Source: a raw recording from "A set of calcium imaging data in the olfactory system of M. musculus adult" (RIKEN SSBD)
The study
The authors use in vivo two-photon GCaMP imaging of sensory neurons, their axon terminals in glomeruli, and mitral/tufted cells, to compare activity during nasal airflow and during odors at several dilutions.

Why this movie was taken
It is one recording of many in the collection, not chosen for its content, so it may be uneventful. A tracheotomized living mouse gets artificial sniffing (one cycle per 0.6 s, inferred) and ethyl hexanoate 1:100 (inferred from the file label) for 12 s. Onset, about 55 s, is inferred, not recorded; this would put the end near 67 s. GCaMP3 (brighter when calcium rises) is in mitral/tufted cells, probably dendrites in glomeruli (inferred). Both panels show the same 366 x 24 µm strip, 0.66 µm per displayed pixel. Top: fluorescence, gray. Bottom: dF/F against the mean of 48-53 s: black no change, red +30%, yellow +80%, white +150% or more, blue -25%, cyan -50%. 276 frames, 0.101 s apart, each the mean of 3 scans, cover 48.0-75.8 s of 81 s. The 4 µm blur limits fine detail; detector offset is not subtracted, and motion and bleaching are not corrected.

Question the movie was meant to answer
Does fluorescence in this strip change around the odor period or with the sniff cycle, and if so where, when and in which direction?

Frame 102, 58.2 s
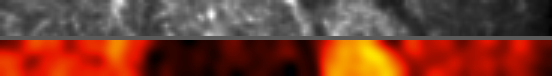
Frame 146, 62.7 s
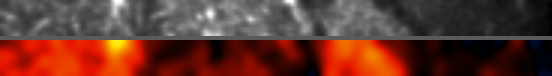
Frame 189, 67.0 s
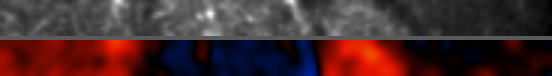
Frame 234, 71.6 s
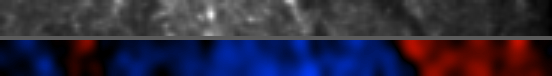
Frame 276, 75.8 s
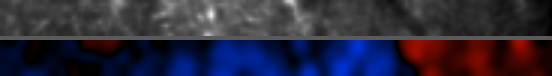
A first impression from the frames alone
One glomerulus rises again at odor end and stays active for about 3 s. In the frames this territory is about 15-35% above average near 67.0 s, brighter at 67.8 s (about 35-40%, hotter locally), still positive at 68.6 and 69.4 s, and near average at 70.2 s. The flank loses its pulses within about 0.5 s of odor end, so odor lingering in the whole nose and slow indicator decay are poor explanations. A rise, and not merely a slow fall, suggests an OFF component. Inference: release from odor-period inhibition (lateral or GABA-B), recovery of axons from depolarization block, or a high-affinity receptor still seeing trace odor. The last would also suit slow buildup and slow offset.

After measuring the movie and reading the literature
One glomerulus outlasts the odor, sometimes rising again
When a 12-second odor ends, neighboring odor signals in this strip of mouse olfactory bulb vanish within half a second, but in all four repeats one patch stays active for over a second, and in two of them it clearly brightens again before fading.

The tests that would decide the cause (blank valve, odor trace, other durations, sensory axons, inhibition block) cannot be run on these files, and one test of suppression came out against it. What follows is a firm observation with an untested mechanism.

The strip holds four territories. The left flank (G1) follows every sniff of ethyl hexanoate; the next (G2) already pulses with airflow; the far right (G4) responds at once and fades. G3, between the dark gaps, is slow: it reaches half-maximum at 0.9-1.1 s, against 0.1-0.2 s in G4.

At odor end G1 falls with a time constant near 0.2 s and G4 drops below baseline. G3 does not. In 4 of 4 movies it stays up for 1.1-1.6 s and crosses zero at about 3 s. Its fall is also interrupted: the two-sniff step is positive in 4 of 4 (+5.1 to +13.9%). As a sharp rise it is secure in 2 of 4 movies, where the one-sniff step exceeds all 53 odor-period windows; in the other two, 19% and 26% of windows match it. So the first reader's 'rise' holds in the main movie, where it is brief, but is not equally strong everywhere. The change stops at G3's borders. Drift, saturation, duplicate frames, blur and averaging do not produce it; a valve or pressure effect is not excluded.

The reader's rejection of odor lingering in the whole nose and of a slow indicator is supported. Release from suppression is plausible: G3 dips at the G1 peak in 38 of 44 late sniffs. But a delayed response would look similar, larger G1 pulses do not bring deeper dips, and the missing-dip test fails in FOV1_3. A receptor or axon block predicts an early strong response that is absent.

A lasting drive is suggested by the slow onset and weak sniff modulation. A preprint finds that esters turned to acids in the nose give late, weakly modulated responses. Ethyl hexanoate is an ester (established knowledge); that G3 reads its product is inference.

The nearest known result is PMC13066794, which reports glomerular OFF responses that mirror ON responses. What remains is one glomerulus that is excited in odor, outlasts it and in some trials rises again, resolved by sniff. It is one territory in one field with one odor and dose, so I claim no wider group. The source paper could not be read. I score it a repeatable new case of a known kind.

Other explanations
Rebound or OFF response within this glomerulus's own circuit, without lasting sensory input: about 25%. For: OFF responses are in print. Against: G3 is excited, not held below baseline, during odor.

Persisting chemical drive alone (residual ester or its acid metabolite in mucus): about 20%. For: slow onset, weak sniff modulation, long tail, late sniff phase in the tail of 3 of 4; in FOV1_2 and FOV1_3 the one-sniff rise is within odor-period fluctuation, so a held level may suffice there. Against: it does not predict the sharp rise in FOV1_1 and FOV1_4.

Receptor or axon block recovering as odor thins: about 8%. For: gives a rise and then a fall. Against: it predicts a strong early response; G3 is slowest and has no early transient.

Odor lingering in the whole nose, or slow indicator: under 3%, since G1 and G4 fall within about 0.3-0.5 s.

Artefact: about 4%. Both panels come from the same recording, so they do not test focus; a focus shift would have to affect G3 alone in four movies. A pressure or flow change at valve closing is a possible trigger and was not testable.

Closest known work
Nearest: PMC13066794 (passages opened). Mouse mitral/tufted glomeruli show OFF responses, anticorrelated with ON responses. Same: glomerular activity after odor, and inversion below baseline. Left as new: one glomerulus excited in odor that holds or rises at its end, followed sniff by sniff.

PMC13684750, preprint (passages opened): nasal conversion of esters to acids gives delayed, weakly sniff-modulated glomerular responses. Same: ester, late and weakly modulated glomerulus beside fast ones. Differs: no offset rise in the passages read; no acid tested here.

PMC4219419 (passages opened): mitral cells with slow rise and decay and occasional off-responses. Differs: single cells.

PMC8059884 (passages opened): prolonged glutamate signals and slow facilitating rises on mitral/tufted dendrites. Differs: no offset rise in the passages read.

PMC3578271 (passages opened): OFF responses in juxtaglomerular cells that follow odor end when duration is varied. Differs: cell bodies; duration was tested there, not here.

Opened without a useful match: PMC5719977, PMC4863144, PMC11908152, PMC4672005, PMC6385289.

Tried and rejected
Rejected: slow indicator decay and whole-nose lingering, drift, duplicates, saturation, light from neighbors (opposite sign). Averaging: each frame is the mean of 3 scans (0.1 s) with 4 um blur, far shorter and narrower than a tail over 1 s across roughly 30 um; it cannot create the tail but hides finer timing. The baseline choice (48-53 s) sets the zero level, not the step. The excerpt ends at 75.8 s, so recovery from the undershoot is not seen.

Went against the reading: one-sniff step not exceptional in FOV1_2 and FOV1_3; window dependence in FOV1_1 to FOV1_3; pulse size against dip depth; missing-dip test failing in FOV1_3; tail phase differing in FOV1_2. The strong slow anticorrelation of G3 and G4 after odor (-0.93 to -0.99) is not used, since any two opposite trends give it.

